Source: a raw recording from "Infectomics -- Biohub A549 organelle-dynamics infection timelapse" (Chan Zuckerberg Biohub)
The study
The archive films live human A549 lung adenocarcinoma cells carrying fluorescent reporters, in 3D over time on the Mantis label-free and light-sheet microscope, with or without flavivirus infection. With this marker, 45 fields received dengue virus and 9 were uninfected controls.

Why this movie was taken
It is one of many fields collected to follow organelles during infection, not chosen for what it shows. It shows well A3, dengue virus at MOI 5. Left: light-sheet fluorescence, green = TOMM20 (mitochondria), magenta = pAL40 (viral infection reporter). The record does not explain pAL40; from general knowledge, such sensors are anchored in the endoplasmic reticulum and move into the nucleus when cut by the viral protease. Right: label-free phase of the same field, one plane. 67 frames, 30 min apart, about 4 to 37 h after infection; 0.227 µm per pixel. Frame 59 is empty (black). Fluorescence is a projection that may not span the cells' whole depth, shown at gamma 0.7 with fixed contrast; the brightest parts can saturate. Bleaching, drift and focus are uncorrected.

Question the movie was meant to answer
Do mitochondria, reporter signal and cell appearance change over time after dengue virus is added, and if so when and in which cells?

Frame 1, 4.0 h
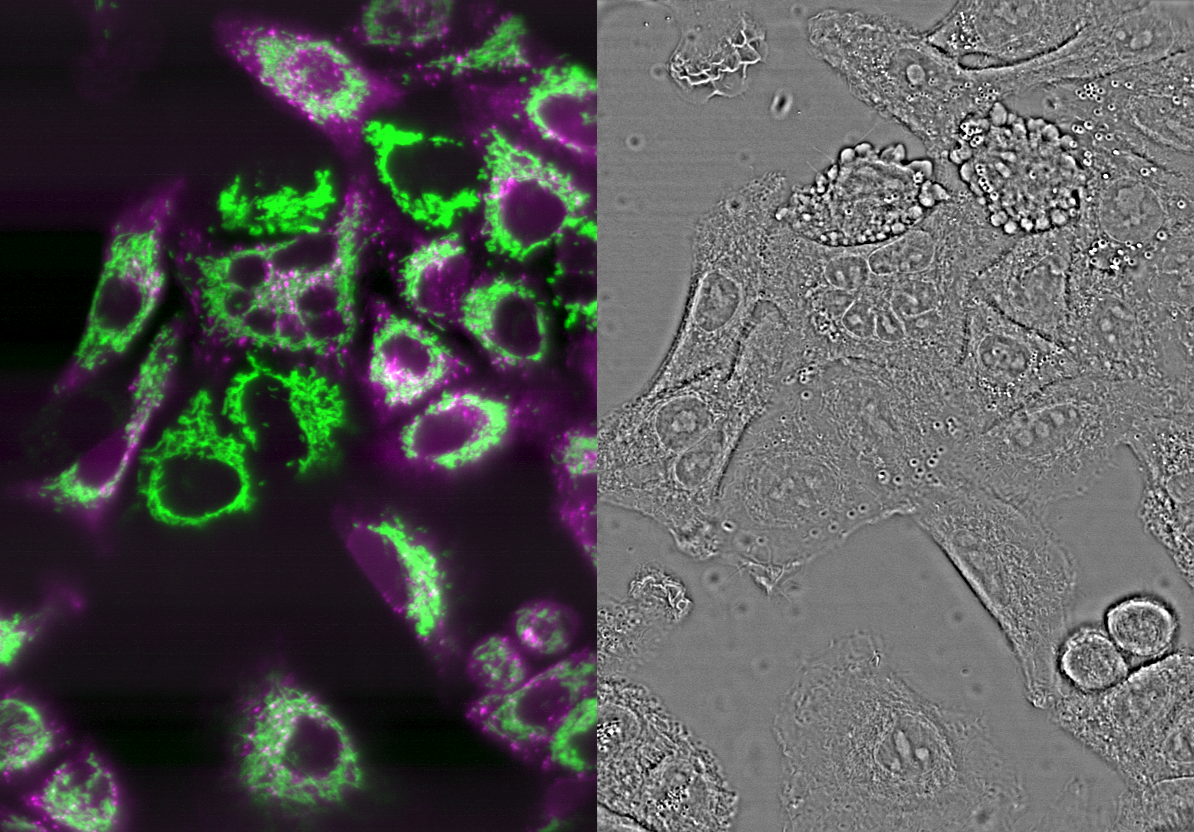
These A549 cells carry two reporters. TOMM20, a receptor of the import complex in the outer mitochondrial membrane, outlines mitochondria that constantly fuse, divide and travel on microtubules. pAL40 is probably an ER-anchored sensor whose fluorescent part enters the nucleus when cut by dengue protease. Dengue enters by endocytosis, translates its polyprotein at the ER and replicates in ER-derived membranes. In other work its protease also cuts mitofusins, and infection alters mitochondrial shape, so the film asks which cells switch the sensor and whether their mitochondria follow.

At 4 h, viral protein should still be scarce. Most cells are spread, with threadlike mitochondria packed around the nucleus. pAL40 is mainly cytoplasmic, with bright puncta that may be lysosomes or reporter aggregates. Several nuclei already hold some diffuse signal, probably baseline leak or overlying ER rather than early cleavage.

The population is mixed from the start. A central cell holds several nuclei or lobes with mitochondria threaded between them. Two adjoining flat cells have strong TOMM20 but almost no pAL40, so they cannot report infection. Two blebbing cells, also pAL40-poor, have clumped mitochondria, a stress or dying state probably too early to blame on dengue. A rounded pair nearby has probably just divided.

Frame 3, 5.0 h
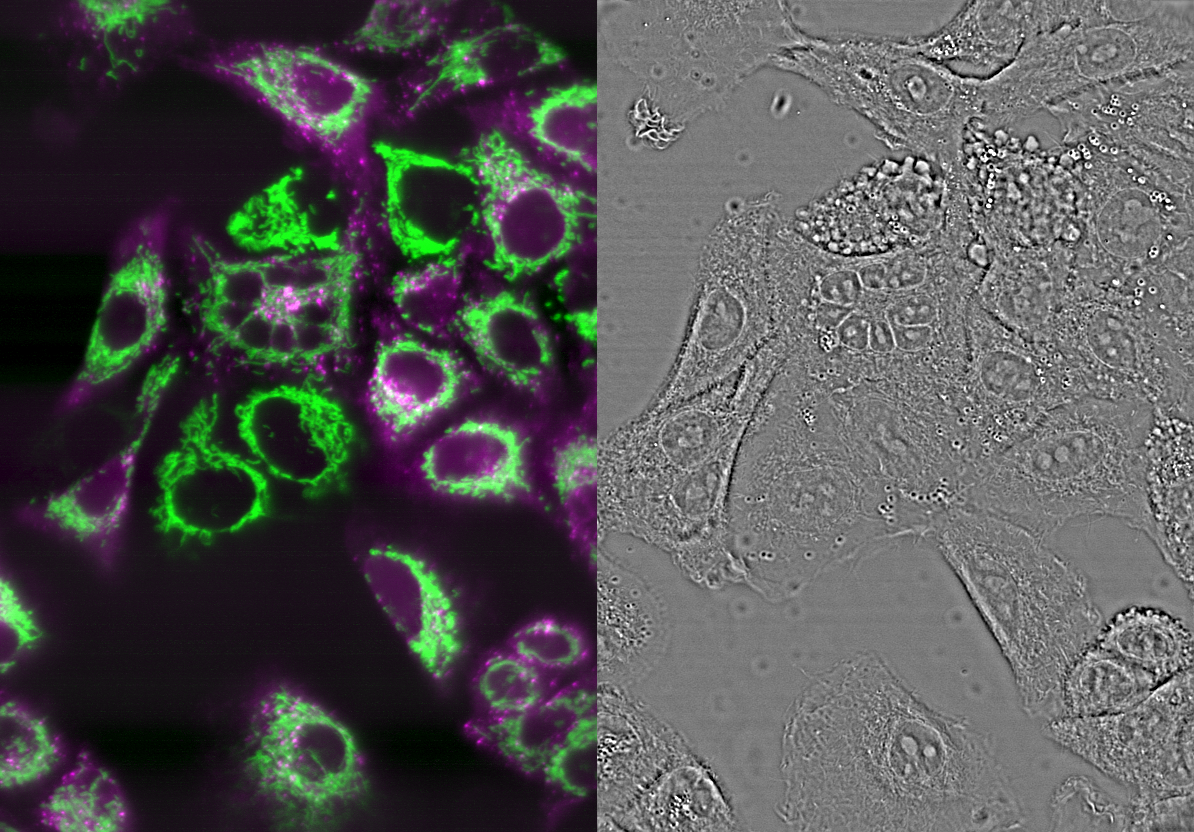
The infected culture is still doing ordinary housekeeping, with no convincing sign of viral protease activity. The rounded pair re-adheres and flattens within the hour, and its mitochondria, scattered at first, settle into rings around the re-formed nuclei. This supports the idea that they are sister cells leaving mitosis, when mitochondria spread back along interphase microtubules.

The two blebbing cells were probably not committed to dying, as I had suggested: their blebs become smaller, and their clumped mitochondria loosen into strands and networks. They may be recovering from stress or still spreading.

In the multinucleate cell, the nuclei or lobes line up in two rows around a hub where pAL40 puncta gather and mitochondria run outward between them. Clustered centrosomes probably organize this, with dynein drawing lysosome-like bodies inward. One pAL40-poor flat cell now encircles its nucleus with mitochondria. Diffuse nuclear pAL40 varies between cells but shows no sustained rise, consistent with viral protein still being scarce.

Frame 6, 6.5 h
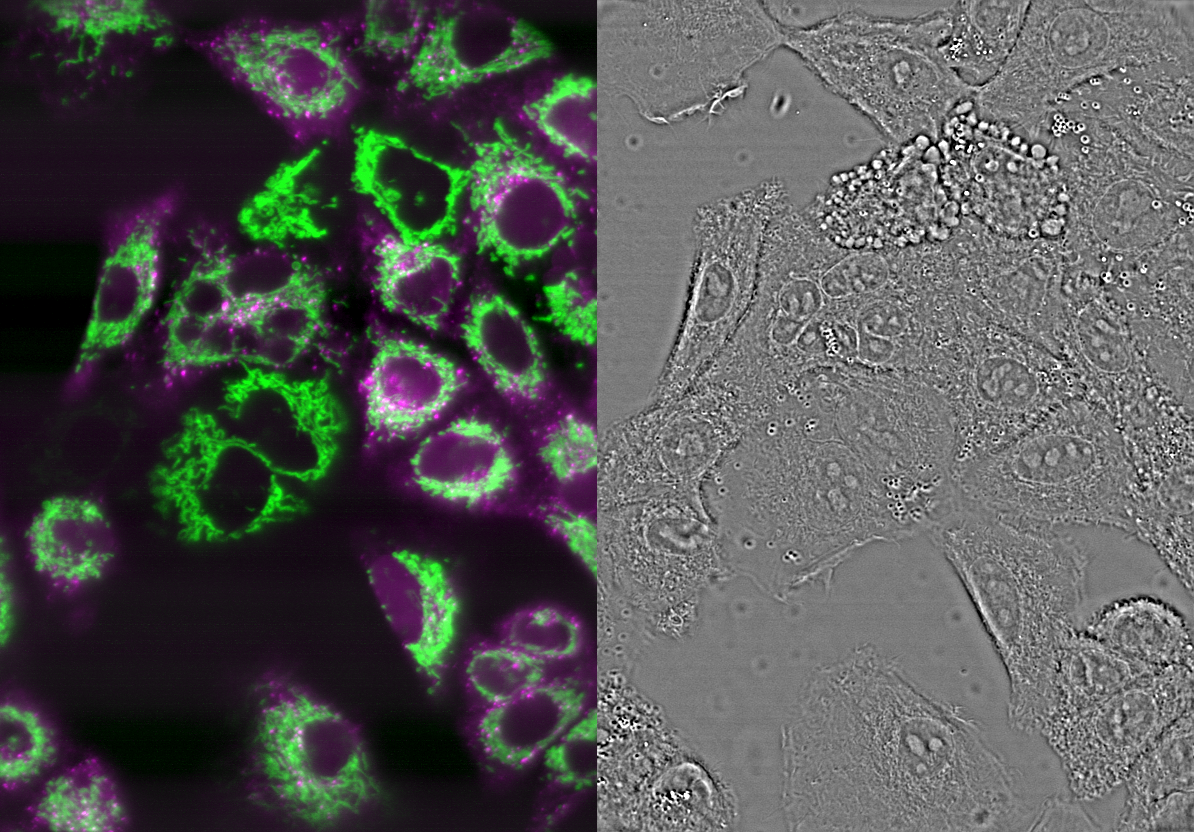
The cells are mostly migrating and rearranging, and most nuclei still show no sustained rise in diffuse pAL40, so dengue protease activity remains undetected. The exception is the spindle-shaped cell beside the gap, whose nuclear signal has crept up steadily to about 1.4 times its 4 h level; that is too small to separate early cleavage from a focus change. In the multinucleate cell, the tight double row of narrow nuclei or lobes opens into a looser group with rounder outlines. The central pAL40 hub stretches into a branching band, as expected if shifting microtubules and motors move nuclei and organelles together. Nuclear fusion cannot be told from overlap here.

The two blebbing cells have drawn together and still bleb prominently, so my suggestion that they were recovering looks premature. Hours of blebbing with threadlike, networked mitochondria also fits poorly with ordinary apoptosis; strong cortical contraction or weak adhesion is more likely.

The flat pAL40-poor pair spreads its mitochondria outward. Its nuclei lie close together without a clear boundary, so it may be one binucleate cell. At the left edge of the group, a migrating cell withdraws its long process between 5.5 and 6 h and gathers its mitochondria around the nucleus.

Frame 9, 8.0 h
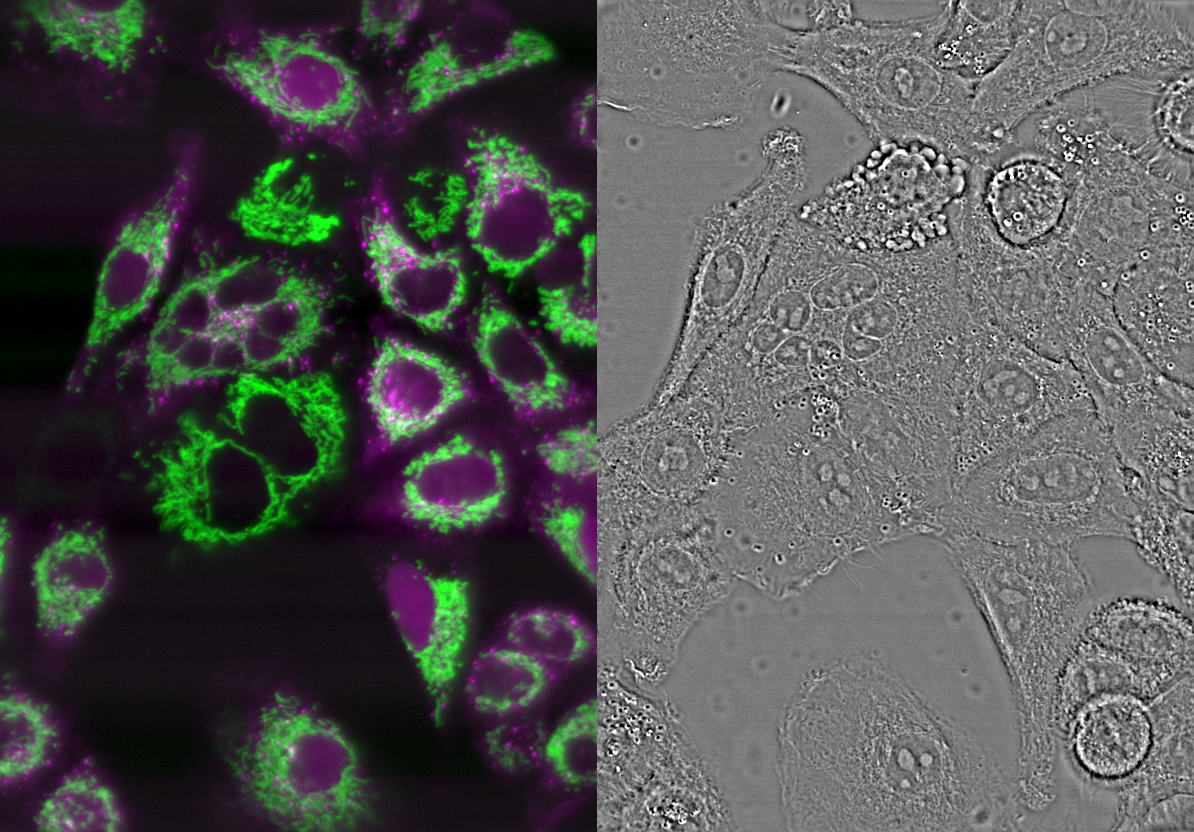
Dengue protease has probably begun to act in a few cells, because nuclear pAL40 now rises clearly. Between 6.5 and 8 h it climbs by about a third in the uppermost spread cell and in the spindle-shaped cell beside the gap, and by about 70% in the isolated cell within the gap, while others barely change. The timing matches a similar ER-anchored sensor, which began entering nuclei at about 8 h (PMC9640912), though focus or leak could still contribute.

Three cells round up between 7.5 and 8 h, probably entering mitosis: one of the blebbing pair, one in the crowded lower-right cluster and one at the upper-right edge, which leaves retraction fibres behind. In the blebbing cell the surface blebs vanish, and the mitochondrial ring around its nucleus gives way to scattered short threads, as expected when the nuclear envelope breaks down and the cortex tightens. The weaker TOMM20 probably reflects a taller cell leaving the imaged depth. This argues further against apoptosis, though only division will prove mitosis; its partner still blebs. Just before rounding, that cell pushed a mitochondria-filled wedge against the neighbour below, whose nucleus was notched there and is now less sharply dented.

The multinucleate cell's nuclei now form a rosette around the pAL40-rich hub, with mitochondria threaded between them, supporting a shared microtubule centre.

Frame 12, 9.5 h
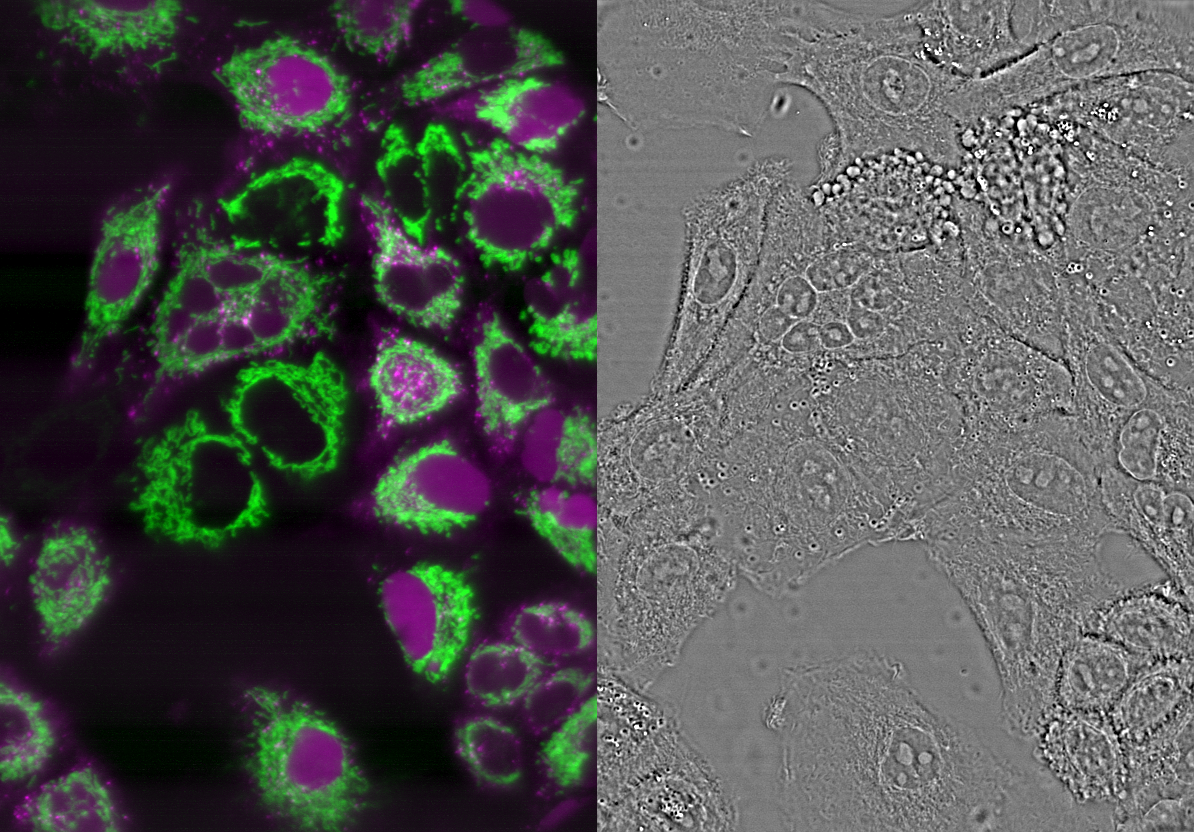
Dengue protease has probably become active in a growing subset of cells, because the nuclear pAL40 rise that began by 8 h continues in every frame. The signal strengthens from 8.5 to 9.5 h in the uppermost spread cell, the spindle-shaped cell and its neighbour above the gap, the isolated cell within the gap, whose nucleus is now nearly three times brighter than at 6.5 h, and cells at the right edge. That makes focus or leak a weaker explanation. The multinucleate cell and several others stay dim; the central cell's bright puncta overlie its nucleus and do not count as switching. Two switched cells gather mitochondria on one side of the nucleus, but the threads do not visibly fragment.

The rounding at 8 h was mitosis in at least two cells. The lower-right cluster gains a cell by 8.5 h, and the rounded bleb-former shows two mitochondria-ringed nuclei by 9 h. Its blebs return, so blebbing is compatible with cycling; whether cytokinesis finished is unclear. Its partner moves mitochondria to the rim around a clear nucleus.

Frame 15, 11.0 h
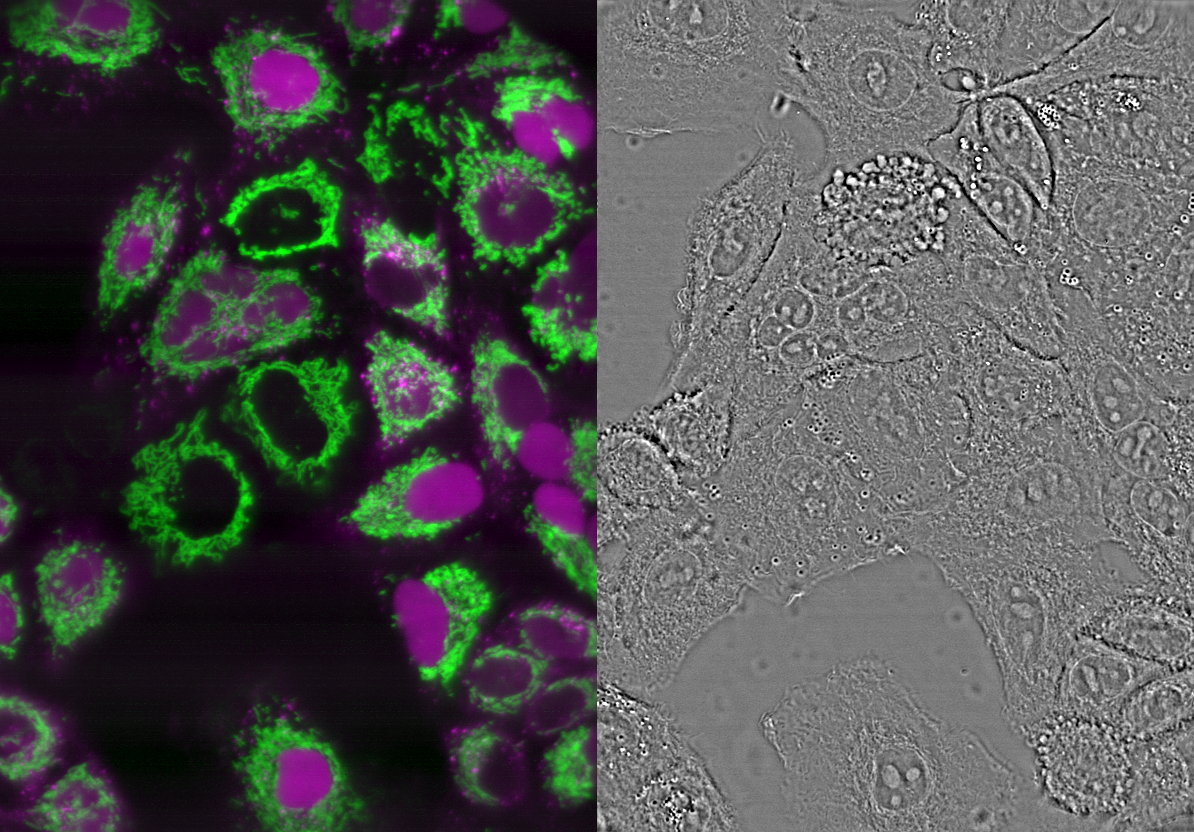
Dengue protease activity probably keeps building in the cells that switched earlier. Diffuse nuclear pAL40 strengthens further in the uppermost cell, the cell above the gap and those at the right edge, whereas the spindle-shaped cell shows no clear further gain. The multinucleate cell may now be joining them: its nuclei brighten together at 10.5 and 11 h, as expected if cleaved sensor is imported from one shared cytoplasm. Its rosette loosens into two groups, with mitochondria still running between them. Mitochondria in switched cells remain threadlike, so any change in shape lags the sensor.

The bleb-former that rounded at 8 h has probably completed cytokinesis: its blebs disappear between 10.5 and 11 h, leaving two smooth, elongated cells, each with a nucleus, and its clumped mitochondria loosen into short threads. The partner still blebs, with mitochondria ringing its nucleus.

At the left edge, a reporter-poor cell rounds by 10.5 h and is replaced by two adjoining cells by 11 h, probably another division; proliferation continues despite the virus.

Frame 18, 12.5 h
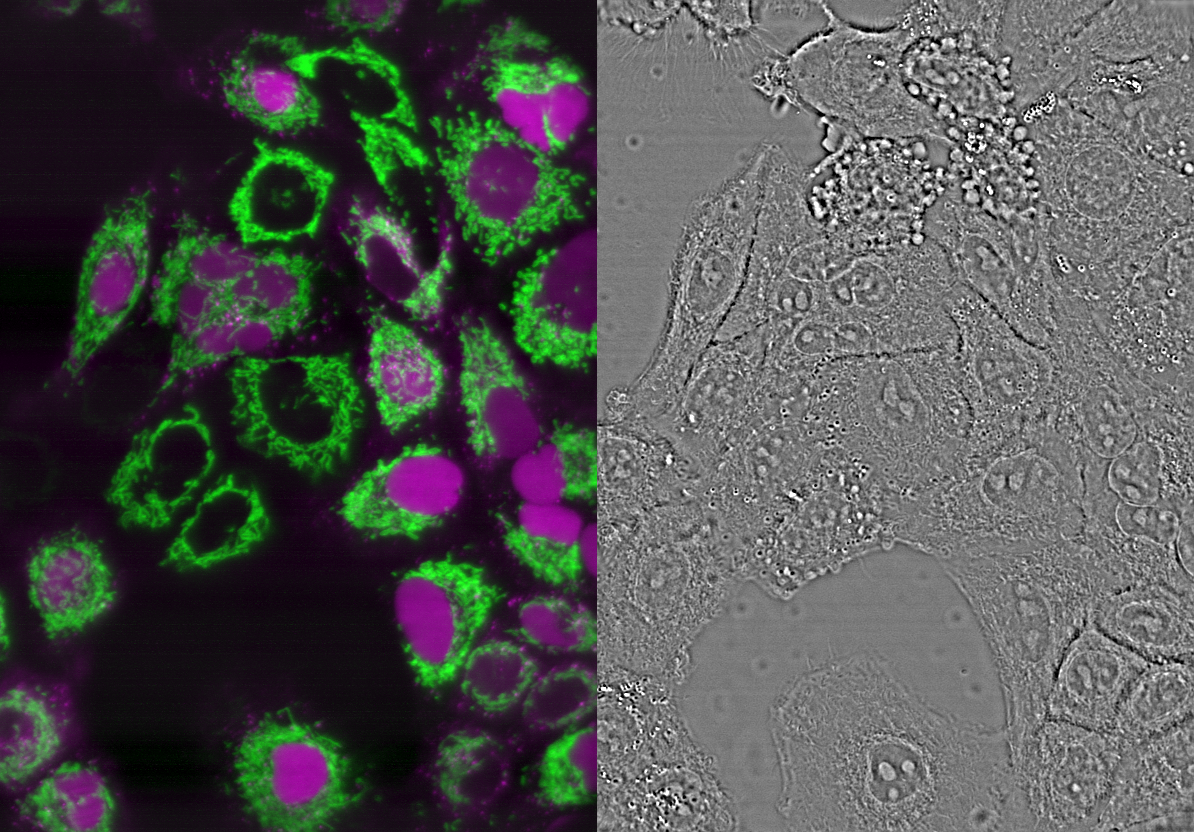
Dengue protease activity is probably spreading to more cells. In the central puncta-bearing cell, smooth pAL40 now fills the whole nucleus beneath its puncta; it was faint at 11 h and is plain by 12 to 12.5 h, so this cell has switched too. Diffuse nuclear signal also rises in the large cell at the upper right, and the multinucleate cell's nuclei keep their modest signal together. Most switched cells still have threadlike mitochondria. The uppermost switched cell contracts by 12.5 h, pulling in its edge and compacting its mitochondria around a smaller-looking nuclear signal; infection stress, ordinary migration and a height change remain possible causes.

One of the flat pAL40-poor cells divides. It rounds at 11.5 h with its mitochondria broken into short, scattered threads, separates them into two groups by 12 h, and both daughters have nuclear rings by 12.5 h. Its neighbour stays in interphase, so my binucleate suggestion is probably wrong; nuclei sharing cytoplasm usually enter mitosis together.

Both daughters of the earlier bleb-former resume blebbing by 11.5 h, while their mitochondria form networks around the nuclei. Their smooth phase was brief, and the inherited behaviour favours persistent cortical contractility or weak adhesion over apoptosis.

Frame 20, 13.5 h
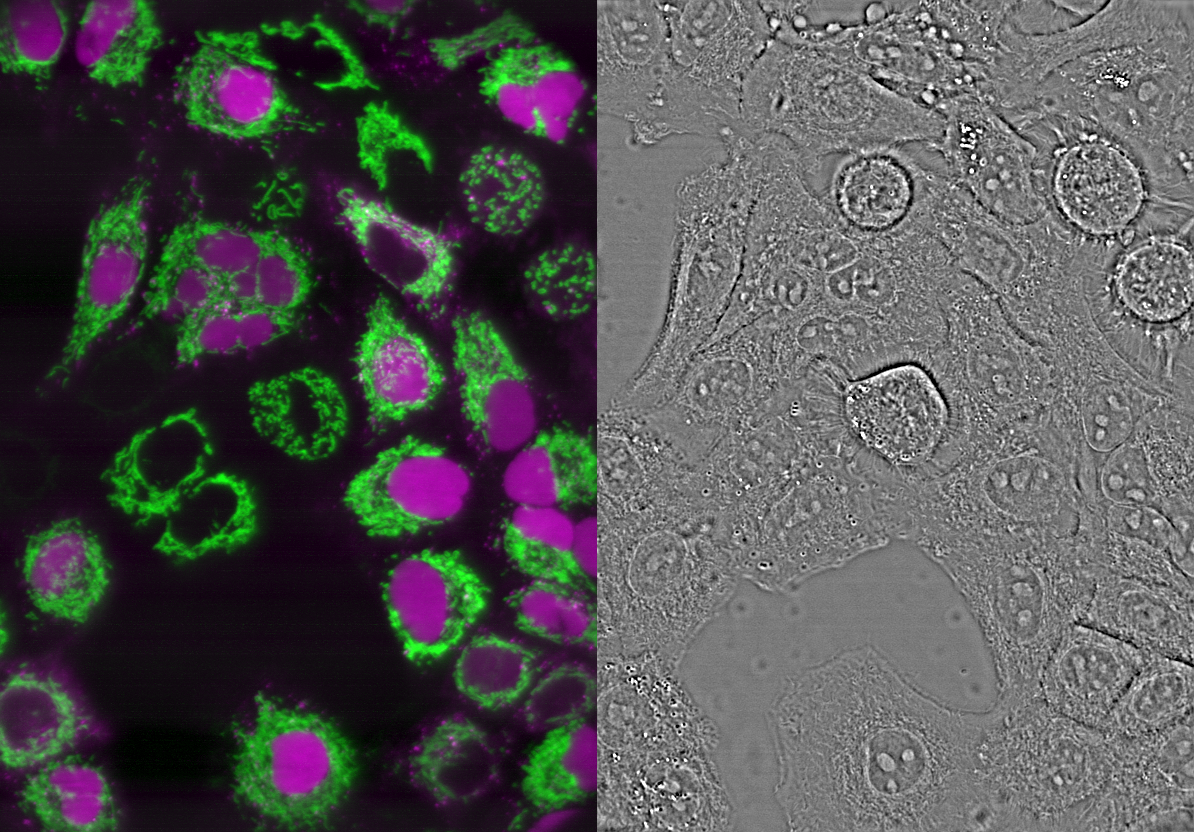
Cells with probable dengue protease activity can still enter mitosis. The switched cell at the right edge rounds by 13 h and the large one at the upper right by 13.5 h. In both, mitochondria break into short, scattered pieces and nuclear pAL40 disappears, probably because nuclear envelope breakdown releases the cleaved sensor into the cytoplasm, although greater height could also dim it. This loss therefore need not mean lower protease activity, and the fragmentation fits Drp1-driven mitotic fission, known from other work, better than viral damage.

Two pAL40-poor cells also round: the blebbing partner by 13 h, losing its blebs, and the undivided flat cell by 13.5 h, with mitochondria around a clear central band where chromosomes probably align. Of the earlier bleb-former's daughters, one loses its blebs and lies flat at 13.5 h, while its sister keeps a fringe of blebs around a visible nucleus.

The uppermost switched cell re-spreads, making lasting infection stress a weaker explanation for its contraction. The multinucleate cell keeps its modest nuclear signal and threadlike mitochondria.

